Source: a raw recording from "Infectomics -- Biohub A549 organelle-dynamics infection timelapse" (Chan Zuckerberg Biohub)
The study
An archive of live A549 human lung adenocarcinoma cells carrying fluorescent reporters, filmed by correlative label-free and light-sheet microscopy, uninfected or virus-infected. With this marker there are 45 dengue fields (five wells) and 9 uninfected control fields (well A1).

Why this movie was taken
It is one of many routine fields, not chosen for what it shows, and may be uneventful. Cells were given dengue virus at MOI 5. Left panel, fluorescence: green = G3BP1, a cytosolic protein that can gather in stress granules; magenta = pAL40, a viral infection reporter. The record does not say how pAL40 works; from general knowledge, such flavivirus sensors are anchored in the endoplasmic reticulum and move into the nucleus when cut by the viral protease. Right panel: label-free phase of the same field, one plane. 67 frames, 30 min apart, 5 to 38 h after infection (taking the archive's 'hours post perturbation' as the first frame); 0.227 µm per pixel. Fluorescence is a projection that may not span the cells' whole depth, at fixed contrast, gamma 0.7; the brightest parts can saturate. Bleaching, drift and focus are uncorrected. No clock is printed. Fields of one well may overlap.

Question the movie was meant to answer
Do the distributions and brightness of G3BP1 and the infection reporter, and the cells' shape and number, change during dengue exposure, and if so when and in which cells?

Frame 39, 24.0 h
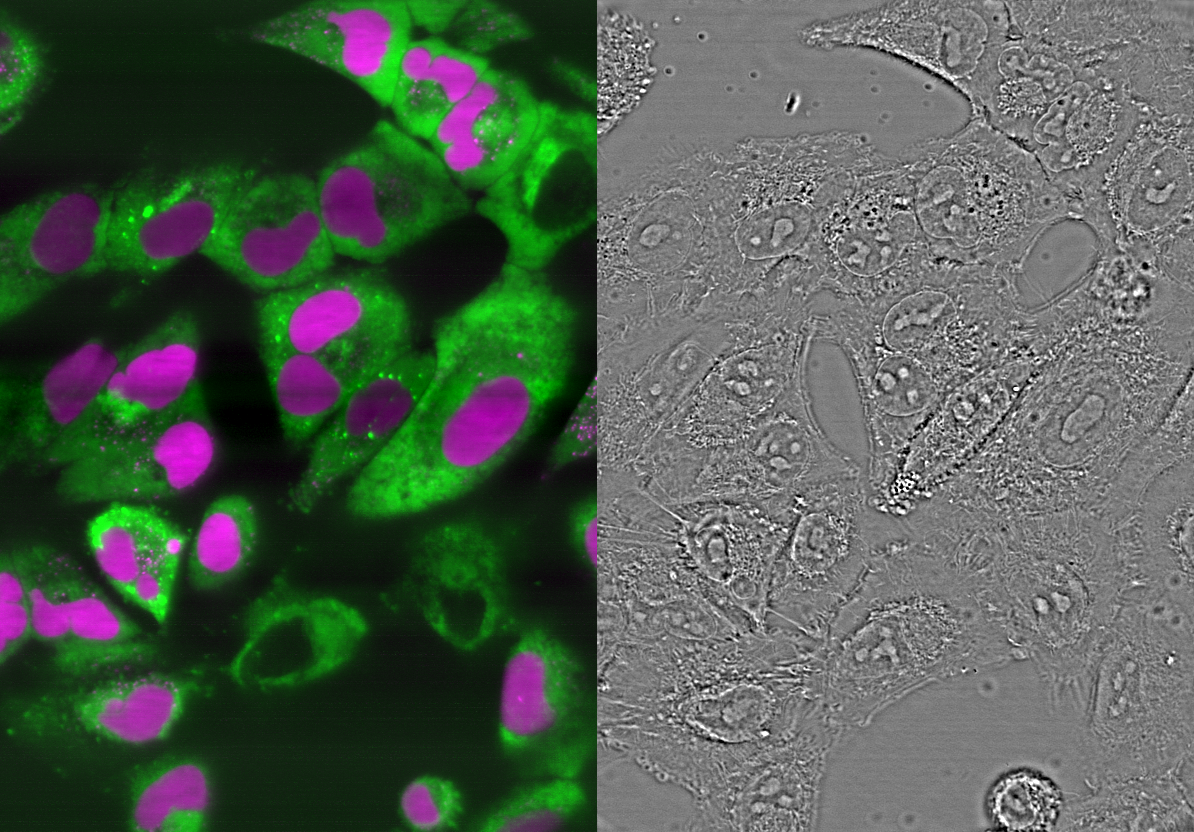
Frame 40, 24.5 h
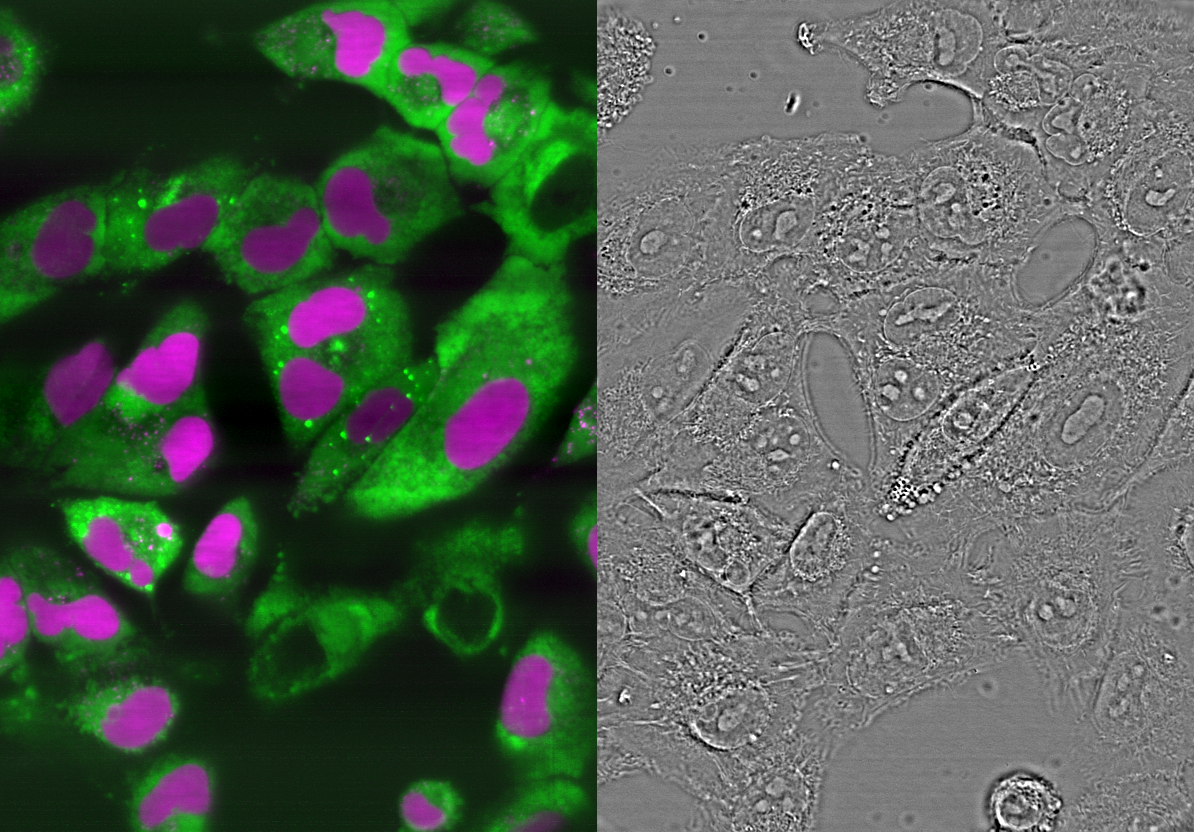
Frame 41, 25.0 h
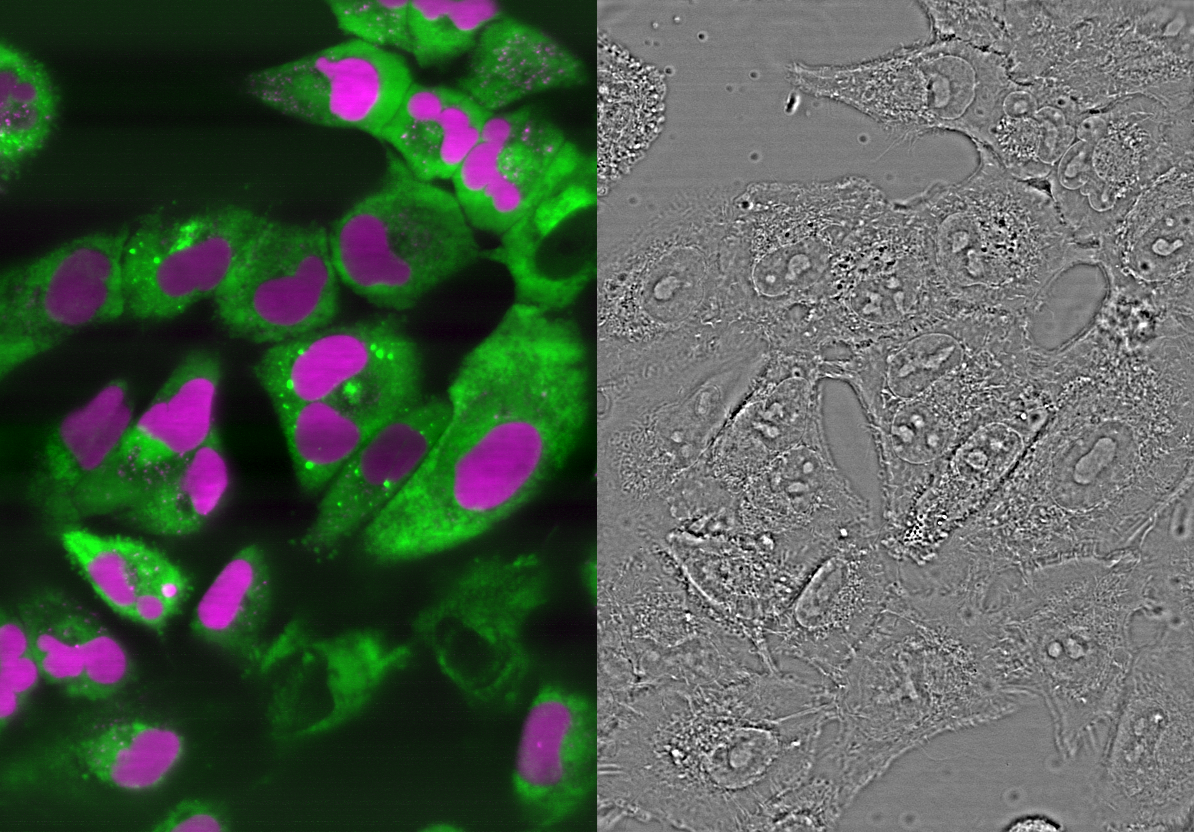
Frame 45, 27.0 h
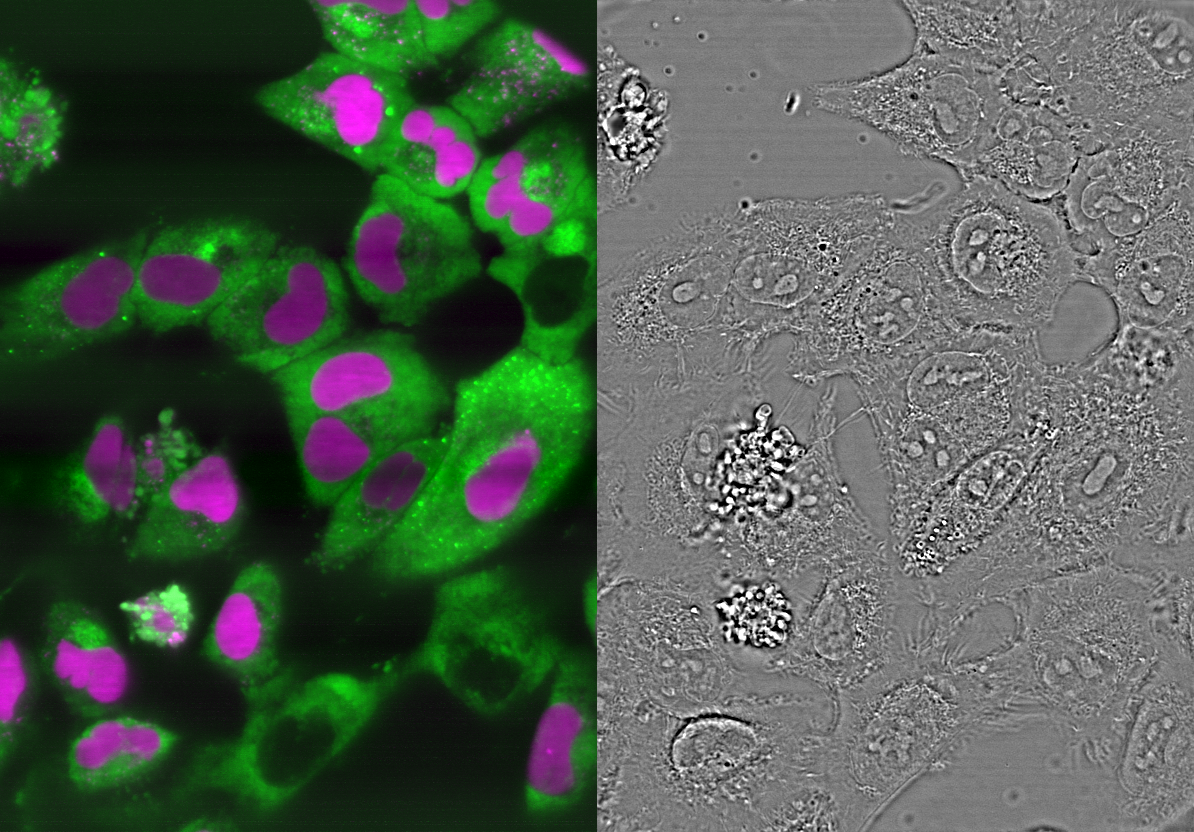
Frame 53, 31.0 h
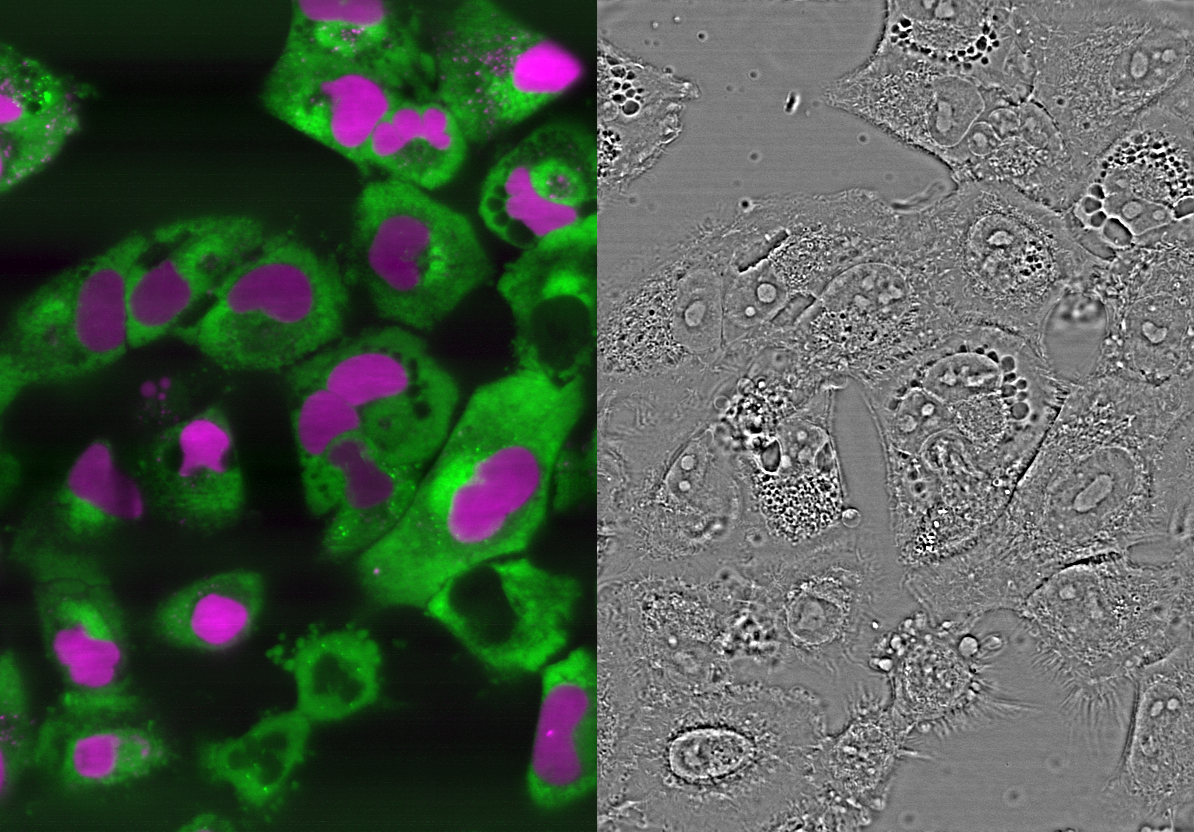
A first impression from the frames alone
G3BP1 granules and vacuoles alternate in the same cell. Frames: the binucleate cell has foci at 24-25.5 h, is smooth by 26.5 h, is vacuolated at 29-31 h, clears by 31.5 h and has foci again from 32.5 h. The cell between the upper row and upper-right group has foci at 28.5-30 h, is smooth at 31-32 h, is vacuolated at 33 h, clear at 34 h and has foci again at 35-36.5 h. The right-edge G3BP1-rich cell also goes from vacuoles (33 h) to fine foci (35 h). Inference: the two states may be successive phases of one stress cycle, for example translation arrest, recovery with membrane or fluid uptake, then renewed arrest. The earlier notes treat them as separate. Two full sequences and one partial one could be coincidence, and the large right-hand cell pulses without obvious vacuoles.

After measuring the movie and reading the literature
Infected cells bubble up, clear, then form granules
In one dengue-exposed field, five of seven cells that filled with clear bubbles for one to three hours showed bright G3BP1 granules within about an hour and a half of the bubbles clearing, but none of three such cells in other wells did, so the two events may simply fall in the same late hours.

What would settle this is missing: blinded scoring over many fields, and a translation reporter with ER and endosome markers. The prompt order did not repeat in other wells, and automatic measures do not support it across cells.

The reader's sequences are nevertheless in the pixels. The binucleate cell carries G3BP1 foci at 24-26 h, is smooth by 26.5 h, fills with round voids at 29-31 h, clears, and forms foci again at 32.5 h. The second cell does the same about three hours later. The right-edge cell goes from vacuoles to foci, with brief overlap. A triangular cell repeats the full order and the cell above it shows vacuoles then foci. An upper-row cell has a 3 h gap. A ring cell clears and never forms foci. In this field, then, foci start 0-1.5 h after clearing in 5 of 7 cells, against 2.4 expected when foci histories are swapped between cells (P=0.029). These are neighbours, scored unblinded after the idea was known.

Other wells count against a rule. In A2 two cells form rim foci only about 5 h after clearing, one cell holds both states, and two stay vacuolated; in B1 one clears without foci and one goes from foci to vacuoles to collapse. In A3 one vacuolated cell dies. Overall 5 of 10 reversible cells show the prompt order. Two controls show no such bouts in 16 sampled frames each, so absence is likely but not complete.

The detectors follow the eye in parts of two traces, but also score holes with foci in the binucleate cell at fr 38-40, give no clear exclusion, and give an opposite lag in the second cell. I attribute this to cross-talk, without proof.

A projection artefact is unlikely: voids show in single-plane phase, and a touching cell keeps its foci while the binucleate cell is smooth. A stage jump precedes the vacuoles by 2-3.5 h and is not excluded as a trigger.

I put coupling in some cells at 40%, about equal with coincidence of two late events. Translation arrest is a guess. The fading of a perinuclear G3BP1 body at foci onset is seen by eye in a few cells only.

Sporadically oscillating granules in dengue infection are known (PMC5225315), as are transient vacuoles with another virus. The record reports nothing of this. What remains new, after a limited search, is the vacuole-granule order in single cells.

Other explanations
1. Two independent late-infection events falling in the same hours (about 45%, the leading single rival). For: vacuoles cluster around fr 46-61 in all four dengue movies; many cells have foci without vacuoles; prompt order absent elsewhere. Against: permutation P=0.029 in this field.
2. Water or volume change: vacuole shrinkage alters crowding and condenses G3BP1 without a translation signal (about 15%, a form of coupling). For: hyperosmotic condensation is known (PMC7948973, abstract only). Against: foci last hours; volume not measured.
3. Handling disturbance (about 10%). For: a stage jump at about fr 40-42 in all four dengue movies, followed by vacuoles 3.5 h later in this movie and about 2 h later in B1. Against: one control jumps too, without a bout in the frames viewed; neighbours vacuolate hours apart. A's first foci (fr 39) precede the jump.
4. Focus, projection or sampling artefact (under 5%). The projection may miss depth, so foci could leave it. Against: the cell touching A keeps its foci while A is smooth at fr 44-48, and the voids of A and B also show in the single-plane phase panel (supplied frames, 29.5-31 and 33 h). No averaging was applied; gamma cannot create or remove voids. Half-hour sampling cannot order events closer than 0.5 h.
5. A death programme such as paraptosis (about 15% as a full account). For: some vacuolated cells die (A3, B1). Against: 10 cells reversed.

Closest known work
Nearest: PMC5225315 (opened, passages), Roth et al. 2017. Dengue represses host translation (also in A549) and suppresses stress granules; it recalls that dengue-infected Huh7 cells showed few, sporadically oscillating granules. So on-off granules in dengue infection are known. What is left as new is only the order of vacuoles and granules within one cell; the passages read do not mention it.
PMC4996823 (opened, passages), review citing Ruggieri 2012: HCV-infected, interferon-treated Huh7 cells cycle granules through eIF2α phosphorylation and GADD34. Differs: virus, no vacuoles in those passages.
PMC11581322 (opened, passages): BK polyomavirus causes transient vacuoles of endo-lysosomal origin. Differs: virus, uptake-driven; no passage returned mentions stress granules.
PMC13497286 (opened, keyword search for vacuoles, dengue and oscillation, no match): stress granules in RNA virus infections.
Not opened (abstracts only): PMC5342458 vacuolization in cell death; PMC7508361 Zika in muscle cells; PMC4341466 ISRIB and granules; PMC7948973 hyperosmotic condensates.

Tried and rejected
- Whole-field automatic counts: they mark texture, and hole clusters are as many or more in controls (up to 11.5 per frame, against up to 5.4), so they show no infection effect.
- Per-cell lag correlations: no consistent lag; control cells give similar-sized values. Not support.
- One analysis run returned nothing.
- A fixed repeating cycle: not supported; no cell has two vacuole bouts.
- Strict exclusivity: rejected; cell C and an A2 edge cell hold both states.
- Not run: blinded scoring, a permutation test on all ten cells, every-frame scoring of controls, the other 40 dengue fields. Cannot be run here: translation, eIF2α, ER, endosome or volume readouts.

